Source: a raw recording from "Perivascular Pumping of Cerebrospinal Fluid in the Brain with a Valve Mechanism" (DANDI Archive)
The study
The authors image penetrating branches of the middle cerebral artery in living mice by two-photon microscopy, at 0 and 100 µm depth, and ask how arterial wall motion could pump cerebrospinal fluid along the spaces around these vessels.

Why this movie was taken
It is one of many recordings, from several mice, made to study how vessels respond when whiskers are stimulated with air puffs. It was not chosen for what it shows and may be uneventful. This is male C57BL/6JRj mouse 311, 80 days old, recording 5, at 0 µm (upper plane). FITC dye in the blood (910 nm excitation) makes lumens bright, so their width reports vessel diameter; vessel walls and the surrounding fluid are not labelled. The round profile near the centre is the penetrating artery in cross-section; the other vessels are not identified. One grayscale panel, 178 frames, 0 to 89.04 s. By protocol timing: baseline 0-30 s, air puffs 30-60 s, no stimulus afterwards. Each frame averages 57 raw frames (0.5 s), so heartbeat pulsation is not resolved. Comb-like edges are a scan artefact. Fixed contrast, gamma 0.8, enlarged 3x; motion and bleaching not corrected. Scale not recorded; the picture may be rotated or mirrored.

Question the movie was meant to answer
Does the artery's diameter change across baseline, whisker stimulation and the period after it, and if so, when and how?

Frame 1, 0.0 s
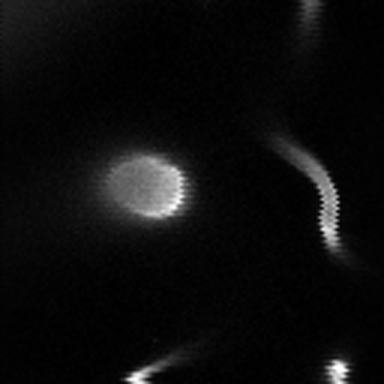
The penetrating artery carries blood from the brain surface down into the cortex, and its calibre largely sets how much reaches the tissue below. Its lumen is filled with FITC-labelled plasma and appears as an oval disc, nearly five times wider than the slender curved vessel beside it, which enters and leaves the focal plane. Red cells exclude the dye, so the dimmer interior and brighter crescent along one flank may reflect a cell-rich core beside a plasma-rich margin, although a tilted course through the focal plane could also produce that asymmetry.

Around the lumen, unlabelled here, lie endothelium, ringed smooth muscle and a fluid-filled perivascular space. In such arteries, smooth muscle normally holds partial tone. When whisker input activates cortex, neurons, astrocytes and endothelium can signal the muscle to relax, usually widening the lumen within a few seconds; tone then returns. That slow wall movement would displace the surrounding fluid, which is why diameter matters for cerebrospinal fluid transport.

The artery is now at rest, 30 s before the air puffs, with an open, well-filled lumen. One frame cannot show how much tone it holds or whether its calibre is drifting spontaneously, so this outline is only the starting reference.

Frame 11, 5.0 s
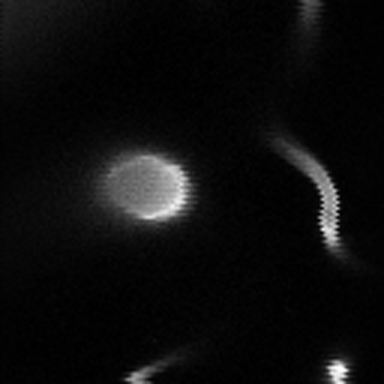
The artery widens at rest, well before any air puff. Its lumen gains about 5% in mean diameter between 0 and 5.0 s, building steadily rather than in one jump, and this is far above the roughly 0.4% scatter seen once calibre is steady. The lower, plasma-bright and dim margins all move outward, the upper one least, so the lumen enlarges rather than slides. The slender neighbouring vessel keeps its place and width, which argues against movement of the whole tissue.

The smooth muscle is therefore probably relaxing, with blood pressure pushing the wall outward as tone falls. A clear rise within the first 5 s also appears in recordings from two other mice in this study, so the start of imaging may itself disturb the animal; that is a guess, because behaviour is not recorded here. Recovery from an earlier constriction, or slow vasomotion, would look the same. The first frame is thus a narrow moment, and a poor resting reference for judging any later response to the whiskers.

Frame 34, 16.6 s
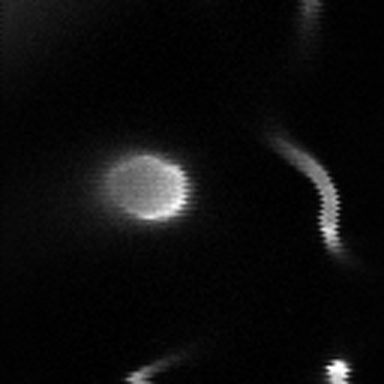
The artery holds its calibre from 5.0 to 16.6 s. Both edges of its lumen stay in place within their blur, and the slender neighbour keeps its course and width. The smooth muscle is therefore probably holding a steady balance between its tone and the blood pressure, with no sign yet of net wall movement that would displace the surrounding fluid.

The early widening neither continues nor reverses. Vasomotion in cortical arterioles often cycles in roughly ten seconds, so a sizeable oscillation should have shown a swing by now. That weakens the vasomotion reading and favours a single settling of tone to a new level.

The bright crescent stays on the same flank throughout, so it reflects a lasting feature, either stable flow layering or the vessel's tilt, rather than passing groups of red cells. This quiet stretch gives a usable pre-stimulus reference.

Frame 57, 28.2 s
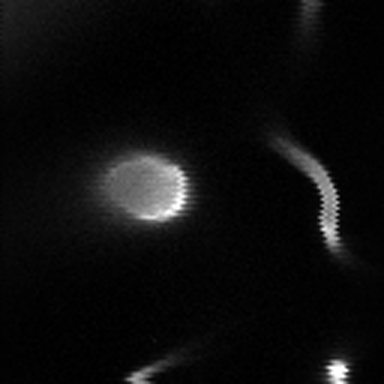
The artery reaches the end of the baseline without a measurable change in calibre. From 16.6 to 28.2 s its mean diameter varies by well under 1%, so the smooth muscle is probably still balancing blood pressure at a steady tone. Together with the preceding stretch, this gives over 20 s with no clear vasomotion; only oscillations below about 1% could be hidden.

What shifts is brightness, and not in all vessels together. The artery's crescent brightens by several percent from about 25.7 s, while a vessel at the field's edge flares in separate bursts of about half a second to two seconds between 21.6 and 27.7 s and then falls back. The slender vessel hardly changes. Bursts that come and go in one vessel fit a varying share of dye-excluding red cells better than a shared axial movement. The crescent's slower change could be a slight tilt, but the lumen outline did not follow it, so this baseline remains a sound reference for calibre.

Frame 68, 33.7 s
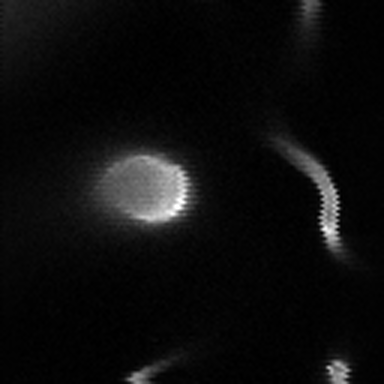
The artery stays at its resting calibre for the first three seconds of the air puffs, then begins to dilate abruptly. Up to 33.2 s its mean diameter remains within about half a percent of rest; by 33.7 s it has gained roughly 3%. The dim flank and the lower margin move out most and the plasma-bright flank follows, so the lumen enlarges along both axes. One step is short, but it is several times the resting scatter.

A delay of about 3 s fits neurovascular coupling known from other work: active neurons and their partners reduce calcium in the smooth muscle, tone falls and blood pressure pushes the wall outward. None of those signals is visible here. In five other recordings from this study the arteries also begin to widen at about 32 to 33 s, which ties the timing to the puffs, though a startle to the puffs would be equally punctual.

A bright vessel at the field's edge dims from 31.7 s, before the artery moves. It dimmed just as much at rest near 8 and 15 s with no change in calibre, so altered red-cell packing is more likely than a depth shift.

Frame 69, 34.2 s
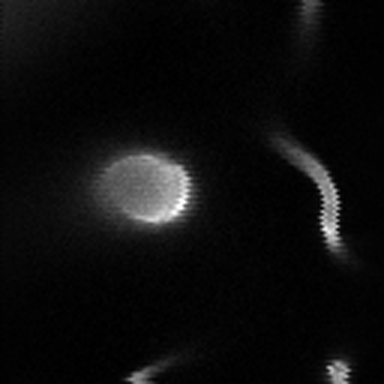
The artery dilates quickly about four seconds into the air puffs. In this half second its mean diameter gains nearly another 3%, to about 6% above rest, and every margin moves outward: the lower one most, the upper and plasma-bright ones by similar smaller amounts, the dim flank least. Smooth muscle is therefore probably losing tone around the whole ring, with blood pressure pushing the wall out. The short axis gains more than the long one, so the oval lumen becomes slightly rounder.

The slender neighbour keeps its width but shifts very slightly away from the artery. That could be a little tissue movement, yet a sideways slide cannot carry opposite margins apart. It may instead be the swelling artery pushing the soft tissue beside it; in awake mice, tissue around penetrating arterioles is displaced as soon as they dilate (PMC7441569). Two consecutive gains in the same direction make a momentary flicker unlikely.

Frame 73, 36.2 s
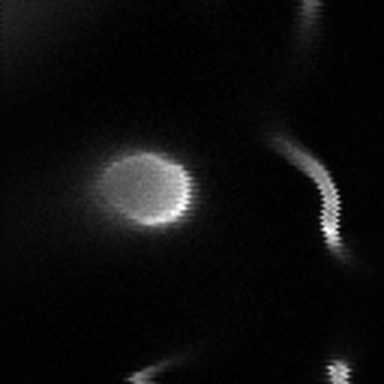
The artery completes its first dilation and then holds it. Its mean diameter climbs from about 6% to nearly 9% above rest by 35.2 s, about five seconds into the air puffs, and stays there to 36.2 s. The whole rise has taken about two seconds. The lower and plasma-bright margins advance most in this stretch, the upper one a little, and the dim flank is too blurred to judge. Opposite margins moving apart cannot come from sideways drift, so falling smooth-muscle tone, with blood pressure distending the relaxed wall, is the likely cause; other arteries in this study peak at the same time.

The slender neighbour has now moved away from the artery by about 1% of the artery's diameter, without widening, as expected if the wall pushes on tissue as well as fluid. The lumen's interior has dimmed by nearly a tenth and the lower edge is softer, so altered red-cell content or a small change in depth or tilt may contribute to the exact size. The expanding wall would be expected to squeeze the unlabelled perivascular space, whose fluid movement is not visible here.

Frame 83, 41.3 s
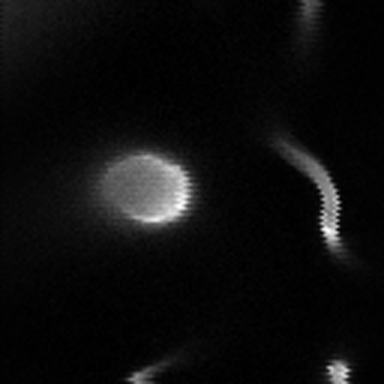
The artery holds its first dilation, close to 9% above rest, until about 37.7 s and then narrows steadily although the air puffs continue. By 41.3 s its mean diameter is about 5% above rest, so it has lost some 40% of the gain. The lower, plasma-bright and dim margins all draw in, while the upper one moves least. The slender neighbour slides back toward the artery as it shrinks, without changing width, as tissue would if the pressure on it eased.

The smooth muscle is probably regaining tone against blood pressure, and doing so more slowly than it relaxed: the rise took two seconds, and this partial return takes over three. Adapting neural responses or fading arousal could cause it. In awake mice given 30 s of whisker puffs, the average arteriole instead peaked within 5 s and then widened further (PMC9780254), so an early decline is not a fixed rule. An inward-moving wall would be expected to give the perivascular fluid more room.

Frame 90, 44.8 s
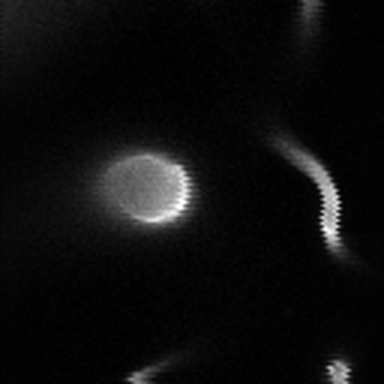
The artery goes on narrowing, then dilates a second time while the air puffs continue. Its mean diameter falls from about 5% above rest at 41.3 s to about 3.5% at 43.3-43.8 s, then climbs back to about 5.5% within one second, by 44.8 s. All the margins move outward together in that rebound, so it is a change in calibre rather than a slide. Smooth muscle is probably relaxing again before its tone has fully recovered.

No change in the puffs is scheduled here, so the trigger is unclear. Renewed cortical activity, a brief movement or a burst of arousal could each relax the muscle; none is recorded. The slender neighbour again shifts away from the artery in step with the rebound, consistent with the wall pressing on the tissue and fluid around it.

The neighbour also brightens along much of its length, most clearly at 44.8 s, without widening. Its plasma share may have risen as fewer red cells, which exclude the dye, pass through.

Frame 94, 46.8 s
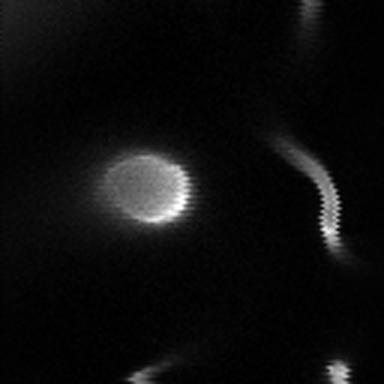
The artery holds its small second dilation only briefly and then narrows again. Its mean diameter stays about 5.5% above rest until 45.8 s and falls to about 4% by 46.8 s, about 17 s into the air puffs, with the plasma-bright, upper and lower margins all edging inward. The slender neighbour moves back toward the artery at the same time. Smooth muscle is therefore probably regaining tone once more, so calibre during the stimulation is fluctuating rather than holding one plateau.

The slender neighbour dims over the same interval along its upper and middle stretches, without narrowing, and undoes its earlier brightening. Its lower stretch looks darker in the middle than along its edges, as expected if more dye-excluding red cells travel in a core flanked by plasma. The rise and fall over a few seconds could reflect a passing fluctuation in red-cell supply. Because it coincides here with the artery's own swing, flow may link the two, but a small shift in depth could also contribute.

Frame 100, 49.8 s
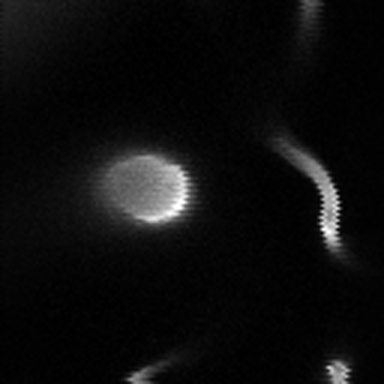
The artery continues to narrow slowly from 46.8 to 49.8 s, nearly 20 s into the air puffs. Its mean diameter drifts down from about 4% to about 3% above rest through small steps, each near the measuring scatter but nearly all in the same direction. The lower and upper margins account for most of it. Smooth muscle is probably still regaining tone against blood pressure, so the puffs alone are not keeping the artery at the calibre it first reached. About two thirds of the first dilation has now been lost, and wall-driven fluid displacement should be slow.

The slender neighbour brightens again, modestly and mostly after 48 s, along its upper and middle stretches, without widening. This time the artery is shrinking rather than widening, so the brightness does not simply follow arterial calibre. A fluctuating share of dye-excluding red cells, common in small cortical vessels, fits this better, though a small tilt could still contribute. Nothing ties this fluctuation to the whisker stimulus.

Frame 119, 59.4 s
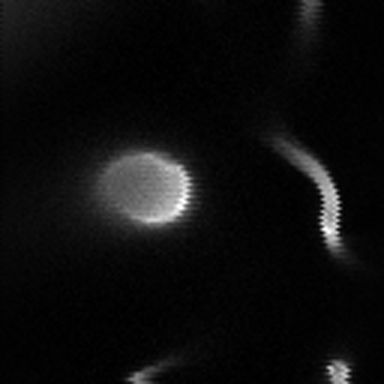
The artery finishes most of its narrowing and then dilates sharply just before the puffs are due to end. Its mean diameter falls to about 1.5% above rest by 52.3 s and stays near 2% until 58.3 s, so it has almost returned to rest with the stimulus still running. Between 58.3 and 59.4 s it gains about 5%, with every margin moving outward and the lower one most, which sideways drift cannot produce. Smooth muscle is probably losing tone around the whole ring, letting blood pressure distend the wall. The slender neighbour shifts away from the artery as it swells.

The trigger is unclear. The rise precedes the scheduled offset. In awake mice a late phase of dilation, partly driven by astrocyte calcium, appears during 30 s of puffs (PMC9780254), but small body movements also widen arterioles (PMC8802326); neither is recorded here.

A vessel at the field's edge darkens sharply for about a second near 51 s and recovers at once, while the artery does nothing abrupt. Dense passage or brief packing of red cells in that one vessel is the likely reason.

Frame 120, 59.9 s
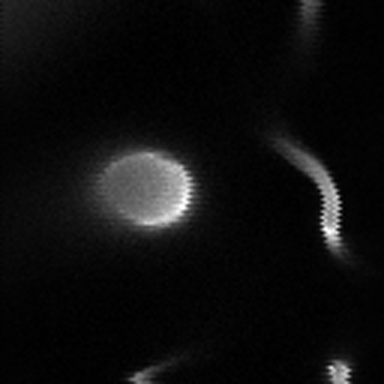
The artery continues the late dilation, so the outline seen at 59.4 s persists and grows just before the puffs are due to end. In half a second its mean diameter gains about another 3%, to 11% above rest, already larger than the first dilation. The lower margin moves out most and the plasma-bright flank next, with smaller advances at the upper margin and dim flank, and the short axis gains more than the long one, so the lumen becomes rounder. All sides of the wall now take part, as expected if smooth-muscle tone is falling around the ring and blood pressure is pushing outward.

The slender neighbour shifts further from the artery, by about half a percent of the artery's diameter, without widening. Tissue movement may account for part of the plasma-bright flank's advance, but not for margins moving in opposite directions; the artery pushing the tissue aside would explain both. The lower edge also softens, so a small change in depth or tilt may add to the apparent gain. This step still precedes the scheduled offset, leaving a late evoked phase, arousal, movement or slow vasomotion as possible triggers.

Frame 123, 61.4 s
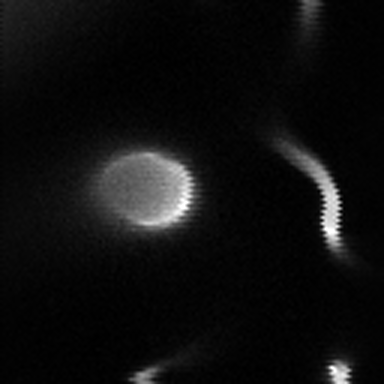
The artery reaches its largest calibre about one second after the scheduled end of the puffs. Its mean diameter rises from about 11% above rest at 59.9 s to about 13% at 60.4-60.9 s and is only just below that at 61.4 s; the short axis is about 16% above rest and the long axis 11%. From its start near 58.3 s the rise has taken about two and a half seconds. Smooth muscle is probably at its most relaxed here, balanced against the stretch of the wall, and the pause at the top means little wall movement to displace perivascular fluid. Tone usually takes seconds to recover, so this does not yet separate a stimulus-linked dilation from arousal or slow vasomotion.

The slender neighbour sits furthest from the artery now, by about 2% of the artery's diameter. It also brightens along its middle and lower stretches, mostly in the last half second, and its darker core fills in without widening. Fewer dye-excluding red cells are probably passing. The artery's lower edge is blurred, so a small tilt or depth change may contribute to the measured size.

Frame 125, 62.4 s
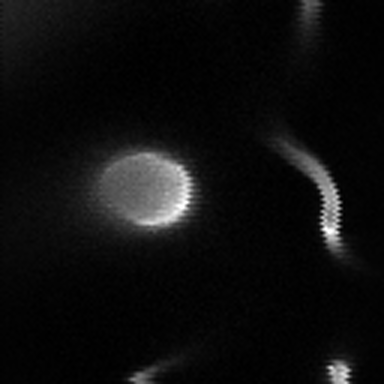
The artery begins to narrow about 2 s after the scheduled end of the puffs. From 61.4 to 62.4 s its mean diameter falls from nearly 13% to about 11% above rest, as the plasma-bright, upper and lower margins all draw in, and the slender neighbour moves back toward it. Smooth muscle is probably starting to regain tone and pull the wall inward against blood pressure, which would give the perivascular fluid more room. Most of the dilation remains. The timing suits recovery after stimulation, but the end of a movement or arousal burst would look the same.

The slender neighbour dims along its length over the same second, and its lower middle stretch again darkens between brighter edges without narrowing. This reverses the brightening at 61.4 s and fits more dye-excluding red cells passing in a core flanked by plasma. The vessel at the lower edge of the field near it is also dimmer than at 61.4 s, so a shared change in red-cell share or a small axial shift is possible.

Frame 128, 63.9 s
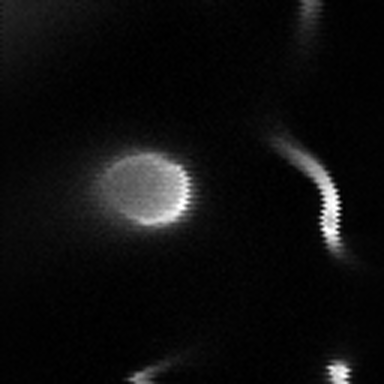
The artery goes on narrowing through about 4 s after the scheduled end of the puffs. Between 62.4 and 63.9 s its mean diameter falls from about 11% to about 8% above rest, frame after frame, with the lower, plasma-bright and dim margins and the upper one all drawing in. Margins closing from opposite sides cannot be tissue drift, so returning smooth-muscle tone is the likely cause. The lumen is still about as wide as at the height of its first dilation.

The neighbour brightens progressively from 62.9 s to well above its usual level, and its dark core largely fills in without widening. Fewer dye-excluding red cells are probably passing, reversing the dimming seen at 62.4 s. A smaller flare in the vessel near the lower edge of the field comes only in the last frame, so the two are not simply changing together. The artery's interior does not brighten with them, which argues against a shared shift in depth.

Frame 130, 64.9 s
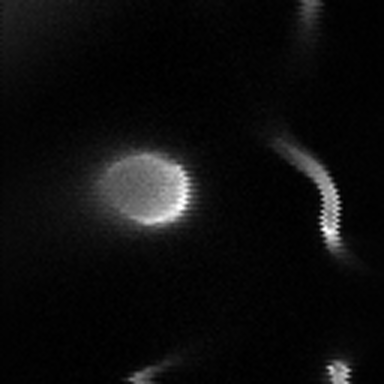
The artery keeps narrowing, now a little more slowly, about 5 s after the scheduled end of the puffs. Its mean diameter falls from about 8% to about 7% above rest between 63.9 and 64.9 s, mainly as the lower and plasma-bright margins draw in; the dim flank is too diffuse to judge. About half of the late dilation is now gone, four seconds after its peak. Smooth muscle is probably still adding tone, and the slowing suits a wall easing toward its resting balance with blood pressure.

The slender neighbour dims along its upper and middle stretches, almost entirely in the last half second, and a dark core returns between brighter edges without narrowing. More dye-excluding red cells are probably passing again. The vessel near the lower edge of the field dims earlier, by 64.4 s, while the neighbour is still bright. That staggered timing fits separate fluctuations in red-cell supply better than one shared axial shift, though a small tilt could still contribute.

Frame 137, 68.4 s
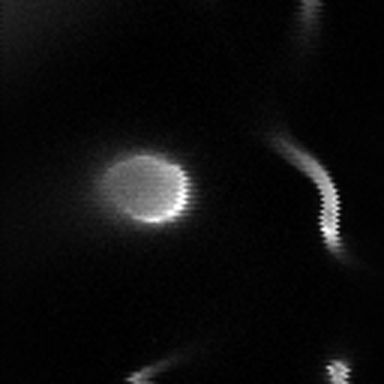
The artery continues to narrow smoothly, about 5 to 8 s after the scheduled end of the puffs. Between 64.9 and 68.4 s its mean diameter falls from about 7% to about 4% above rest as the upper and lower margins draw toward each other. The dim and plasma-bright flanks also retreat, by less than the short axis, so the lumen loses some of its rounding. Opposite margins closing in cannot come from sideways drift, and the slender neighbour eases back toward the artery without narrowing.

Smooth muscle is therefore probably still regaining tone and pulling the wall inward against blood pressure. The gradual return contrasts with the fast rise: relaxation took two to three seconds, while recovery is unfinished after seven. The timing fits recovery after stimulation, but fading arousal or slow vasomotion would look similar. The lower rim also sharpens, so a small depth change may contribute. An inward-moving wall would be expected to give the unlabelled perivascular fluid more room, and at this pace to do so gently.

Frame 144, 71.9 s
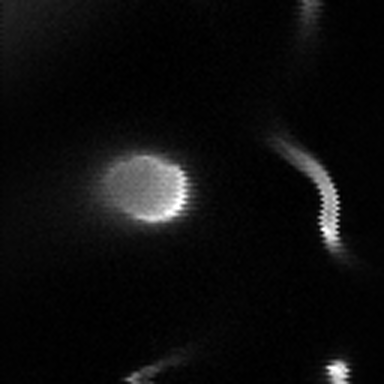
The artery keeps narrowing from 68.4 to 71.9 s, about 8 to 12 s after the scheduled end of the puffs. Its mean diameter falls from about 4% to about 1.5% above rest, nearly as fast as in the preceding seconds, with the lower and plasma-bright margins drawing in most. Smooth muscle is probably completing its recovery of tone against blood pressure. Little of the late dilation now remains, and perivascular fluid should be regaining the last of the displaced room.

The margin between the upper edge and the crescent looks slightly flatter by 71.4-71.9 s. A similar shoulder was present in the resting outline before the puffs, so this is the artery's relaxed-tone rounding giving way to its usual shape rather than a new local constriction, though a small tilt could add to it. The slender neighbour returns close to its original position and flickers modestly without changing width, probably from varying red-cell content.

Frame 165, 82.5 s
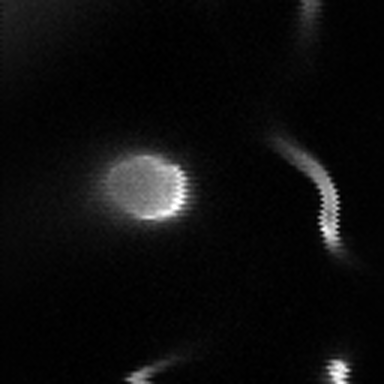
The artery returns to its resting calibre and settles, with no new dilation between 71.9 and 82.5 s. Its mean diameter reaches the pre-puff level by about 75 s, 15 s after the scheduled end of the puffs, and then lies slightly below it, by just under 1%, from about 79 s. That dip is small but persists over several seconds. Smooth muscle may be holding marginally more tone than before, a very weak post-stimulus undershoot. The plasma-bright flank and lower margin make up most of the movement, so a small tilt could account for it instead; a strong rebound constriction is excluded.

Recovery from the late peak has thus taken about 14 s, several times longer than the rise, and any fluid displaced by it would have had a slow return. The shoulder between the upper edge and the crescent persists, as it did at rest before the puffs. The slender neighbour keeps its course and width, with only modest brightness changes.

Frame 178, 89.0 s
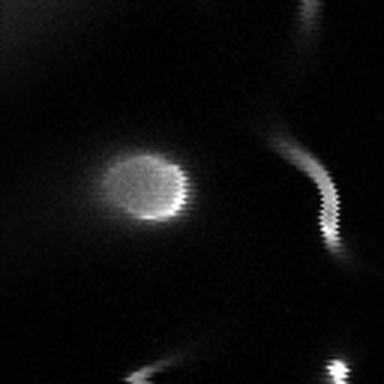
The artery ends the recording at its resting calibre, about 29 s after the scheduled end of the puffs. From 82.5 to 89.0 s its mean diameter rises by about 1%, back to the pre-puff mean, so the slight dip around 79-84 s does not last. The dim flank edges outward while the plasma-bright flank holds or draws in slightly until the last second, so a small tilt may explain part of it. The slender neighbour keeps its width, with only modest brightness changes. Smooth muscle has probably settled at its earlier balance with blood pressure, leaving little net wall movement to displace perivascular fluid.

Across the recording, the artery dilates three times: to nearly 9% above rest by 35.2 s, briefly to about 5.5% near 45 s, and to about 13% near 60.9 s. Each rise takes one to three seconds and each return is slower, the last lasting about 14 s. The first fits neurovascular coupling; the later two have no clear trigger. One trial without a behavioural record cannot separate them from arousal or movement.

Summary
The penetrating artery feeds the cortex below, and smooth muscle in its wall sets its calibre by balancing tone against blood pressure. FITC-labelled plasma outlines the lumen, so wall movement is inferred from its edges. The artery widened by about 5% in the first 5 s, then stayed steady, within about half a percent, until 33.2 s. It then dilated to nearly 9% above that rest by 35.2 s, consistent with smooth muscle relaxing as whisker input activated the cortex. It held until about 38 s and narrowed to about 3.5% by 43.5 s, dilated again to about 5.5% near 45 s, and sank to about 2% while the puffs continued. A larger dilation began near 58.3 s, before the scheduled offset, and peaked at about 13% at 60.9 s. The artery then narrowed smoothly, reached rest by about 75 s, dipped just under 1% below it, and ended at rest. Relaxation was fast and recovery slow each time. Outward wall movement would be expected to press on the perivascular fluid and inward movement to give it room, but neither fluid motion nor muscle activity was labelled.

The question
Yes, the diameter changes. After a steady baseline it rises about 3 s after puff onset, peaks at about 5 s, falls back most of the way during the stimulus with one small rebound, rises highest around the scheduled offset, and recovers over about 14 s. Opposite margins separate, so sideways drift cannot explain it; a small tilt or depth change may affect the exact sizes, since the lower edge blurs when the lumen is widest. In five other recordings, two from this mouse and three from others, the artery also begins widening at about 32-33 s and peaks at 34.5-35.2 s, 10-14% above rest, so the first dilation is tied to the puffs. The later peaks fall at different times in different recordings, so they are not locked to the stimulus in the same way. Without a behavioural record, a startle or movement evoked by the puffs cannot be separated from whisker input itself.

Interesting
The largest dilation starts late in the puffs and peaks after their scheduled end. In awake mice, 30 s of puffs produces a late phase that depends partly on astrocyte calcium (PMC9780254), but fidgeting also widens arterioles (PMC8802326). I am confident it occurred but unsure why. Repeated trials with varied puff duration, no-puff controls, movement tracking and astrocyte calcium imaging would separate these.

The slender neighbour moves away from the artery and back in step with every dilation, by up to about 2% of the artery's diameter, while another vessel at the field's far edge shows no matching sideways shift. The artery is probably pushing soft tissue aside, as reported in awake mice, where tissue moves as soon as the arteriole dilates (PMC7441569). If so, wall pressure reaches the tissue through the perivascular space. Confidence is moderate, because a small tissue shift accompanies it. Labelled tissue around the artery would test it.

The slender neighbour brightens and dims without widening, most strongly at 63.9 s, and a vessel at the field's edge does so on a different schedule, darkening sharply near 51 s. Their shares of dye-excluding red cells probably fluctuate independently of arterial calibre. Line scans counting red cells, with depth tracking, would test this.

